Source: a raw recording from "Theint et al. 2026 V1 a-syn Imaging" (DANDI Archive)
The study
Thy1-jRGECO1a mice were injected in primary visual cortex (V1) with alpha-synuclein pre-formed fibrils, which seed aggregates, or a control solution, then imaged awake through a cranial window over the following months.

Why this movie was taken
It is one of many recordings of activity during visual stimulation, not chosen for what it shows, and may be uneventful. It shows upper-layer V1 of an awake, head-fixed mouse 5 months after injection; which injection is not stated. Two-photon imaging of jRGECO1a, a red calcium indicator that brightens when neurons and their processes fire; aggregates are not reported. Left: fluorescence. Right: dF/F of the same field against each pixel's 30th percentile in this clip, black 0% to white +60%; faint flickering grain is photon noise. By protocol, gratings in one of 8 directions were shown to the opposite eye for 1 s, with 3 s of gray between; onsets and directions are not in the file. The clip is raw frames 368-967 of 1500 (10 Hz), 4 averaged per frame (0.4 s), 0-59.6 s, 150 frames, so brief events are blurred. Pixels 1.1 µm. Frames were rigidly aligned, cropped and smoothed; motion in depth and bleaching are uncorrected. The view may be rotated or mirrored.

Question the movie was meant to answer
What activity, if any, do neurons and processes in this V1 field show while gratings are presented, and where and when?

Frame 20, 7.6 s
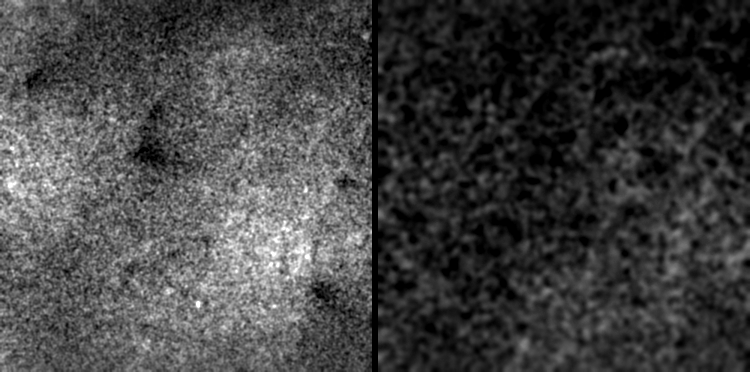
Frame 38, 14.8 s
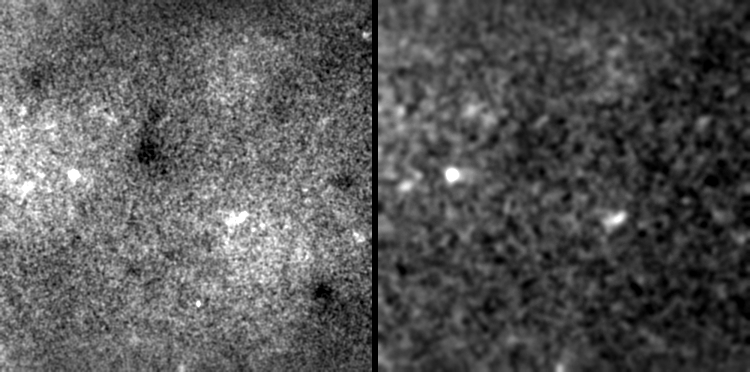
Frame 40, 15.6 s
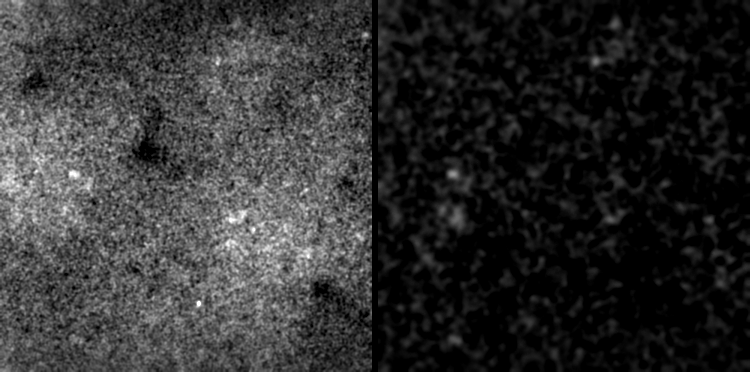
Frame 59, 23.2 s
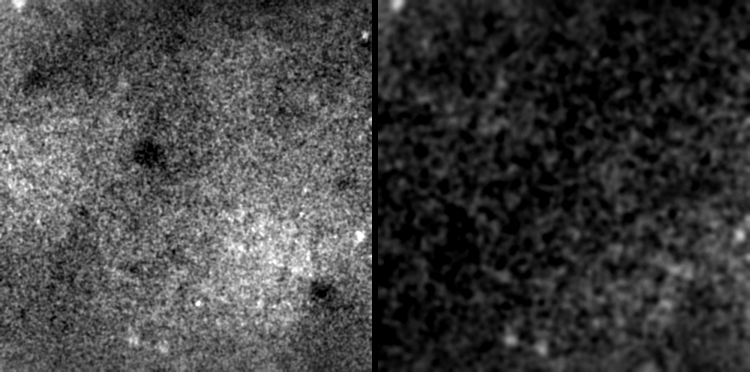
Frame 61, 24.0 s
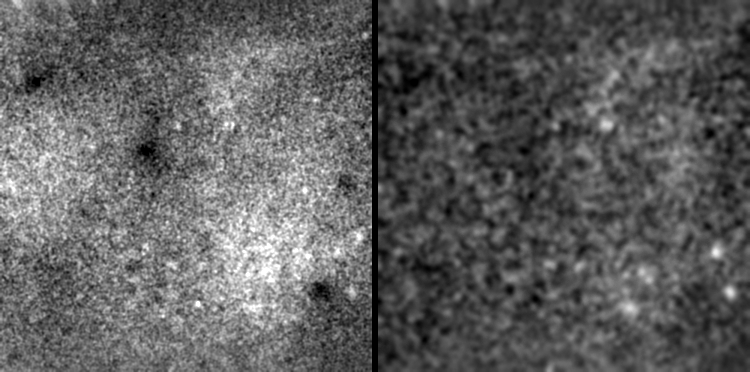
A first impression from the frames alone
The two halves respond at different phases of the 4 s cycle, about 1.2 s apart. Seen: rises favouring the half around the largest gap come at or near 10.8, 14.8, 26.8, 30.8, 46.8 and 58.8 s, all about 2.8 s into a 4 s period of the clip. Rises favouring the far half come at or peak near 4.0, 8.0, 24.0, 36.0, 44.0 and 56.0 s, with a weak one at 48.0 s, all near phase 0. In two cycles (10.8 to 11.6 s and 46.8 to 48.0 s) activity passes from the first half to the second. The notes treat this as preference for different gratings, but the lag is close to the 1 s grating duration. Inference: one half may carry mainly onset-driven input and the other offset or late feedback input; retinotopic delay or a travelling wave are alternatives. Several far rises begin earlier (23.2 and 35.6 s), and the peaks were picked by eye, so the split may be less clean than the list suggests.

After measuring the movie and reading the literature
Two halves of visual cortex differ, lag unproven
In one minute of imaging from mouse visual cortex, one half of the view brightened at a fixed point of the 4-second grating cycle and the other half sometimes brightened about a second later, but both happened in only 6 of 14 cycles, about as often as chance pairing gives, so a true delay between the halves is not shown.

The decisive tests of an offset response, alignment to grating onset and a change of grating length, cannot be run: the file has no onsets. The claim of a fixed 1.2 s lag also came out badly. Upper-left rises occurred at the expected phase in 9 of 14 cycles and lower-right rises in 8; both occurred in 6, against 5.1 expected by chance. A null in which both halves share one latency gives a 1.2 s fold-peak lag in 24% of runs. The measured phase lag is about 0.4-0.6 s with intervals crossing zero, though a planted 1.2 s lag was recovered.

What is seen is a repeatable difference between halves. The listed times are nearly all there. The 4 s component of the difference is 7.6 times its neighbours and explains 38% of variance, its map repeats between even and odd cycles, and motion measures do not remove it. The upper-left rise is strong (+6.8%, p=0.0002); the lower-right rise is not significant by itself (+3.8%, p=0.13). The cycle-averaged field does hold more than one time course (p=0.001), so something beyond amplitude differs. A regression test also favoured a late lower-right excess, but it gives lagged excesses in 7 of 40 splits of other movies, so I give it little weight.

Trial order tells more. Upper-left amplitude repeats after 8 trials (r 0.86) and 4 (r 0.72). The simplest inference is eight directions in fixed order, with an orientation bias in that half. Coarse spatial pattern in the lower-right repeats at 2.8-3.2 s, the same time as upper-left, and not at 3.6 s. Against this, fine pattern repeats weakly at 3.6 and 0 s too, phase 0 is marginal in the coarse test (p=0.053), and lower-right mean amplitude does not repeat.

My reading is an ordinary orientation-biased response in one half and diffuse rises in the other, loosely tied to the cycle. Their cause is untested. The excerpt is one minute of one field, and 0.4 s averaging blurs latency.

No other movie shows a 1.2 s lag: four with clear responses give at most 0.15 s, and one is too weak. The preprint could not be read. Grating-driven neuropil is known (PMC5519560), as are clustered tuning (PMC4974656), ON/OFF domains (PMC9072422) and delayed responses (PMC4537103). Only an unproven later time course in half a field would be new.

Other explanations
1. LR carries an offset or late feedback response (about 15%). For: second time course; LR late rise high on both passes at sequence positions 0, 2 and 5; fine-pattern repeat at 3.6/0 s. Against: no coarse repeat at 3.6 s, late amplitude r 0.35, p=0.25, onset unknown. The decisive tests (onset log, changed grating length) cannot be run.
2. State-driven or spontaneous neuropil rises that fell near phase 0 (about 20%). For: diffuse, present in 8 of 14 cycles, independent of UL. Against: mild clustering near phase 0 (p about 0.05); similar maps in two sets of three events (r 0.76, events selected). Behaviour was not recorded in the clip.
3. Travelling wave or retinotopic delay (under 5%). Against: zero-lag correlation 0.83, no moving peak in the grid, chance pairing of UL and LR events.
4. Depth motion, tilt or screen light (about 5%). For: spot and gap contrast follow the mean signal strongly, which may be depth motion or scattered light (r -0.74 to -0.82), and gapLR follows the difference at r 0.31. Against: difference survives regressors; gap counts follow local surroundings, not one uniform signal.

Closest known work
- PMC5519560 (opened), the nearest: layer 2/3 neuropil in mouse V1 responds strongly to gratings, is coherent to at least 200 µm, and large patches carry direction information. Same: grating-driven neuropil over large patches. Left as new: only a possible second, later time course in half a field, unproven.
- PMC4974656 (opened): weak spatial clustering of tuning in mouse V1. Same: local bias. Differs: cells, shorter scale, no latency.
- PMC9072422 (opened): ON/OFF domains, medians 5,750 and 8,520 µm2. Same: territories differing in onset/offset. Differs: sparse noise, far smaller domains.
- PMC4537103 (opened): early and long-delayed V1 response to flashed gratings, both orientation-selective, in virtually all neurons. Differs: not one half.
- PMC11039481 (abstract only): responses to illusory gratings are delayed and depend on feedback.

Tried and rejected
- Fixed 1.2 s lag: pairing at chance, and not beyond the shared-latency null.
- Regression excess as proof: also found in other movies.
- Motion as the sole cause; uniform light leak.
- Aligning movies by raw frame number: peaks do not share one phase.
- Latency from bright spots: 17 events in 13 spots, too few, phases scattered.
- Not runnable: onset alignment, changed grating length, all 1500 frames at 10 Hz, behaviour.
- Could processing make it? Four-frame averaging (0.4 s) blurs latency and can create or hide a one-frame lag, but not a three-frame one. Per-pixel projection is not involved. The 60 s excerpt (15 cycles, 7 pairs at lag 8) could by chance create the apparent lag (p=0.24). Alignment and smoothing should not make halves differ in time.

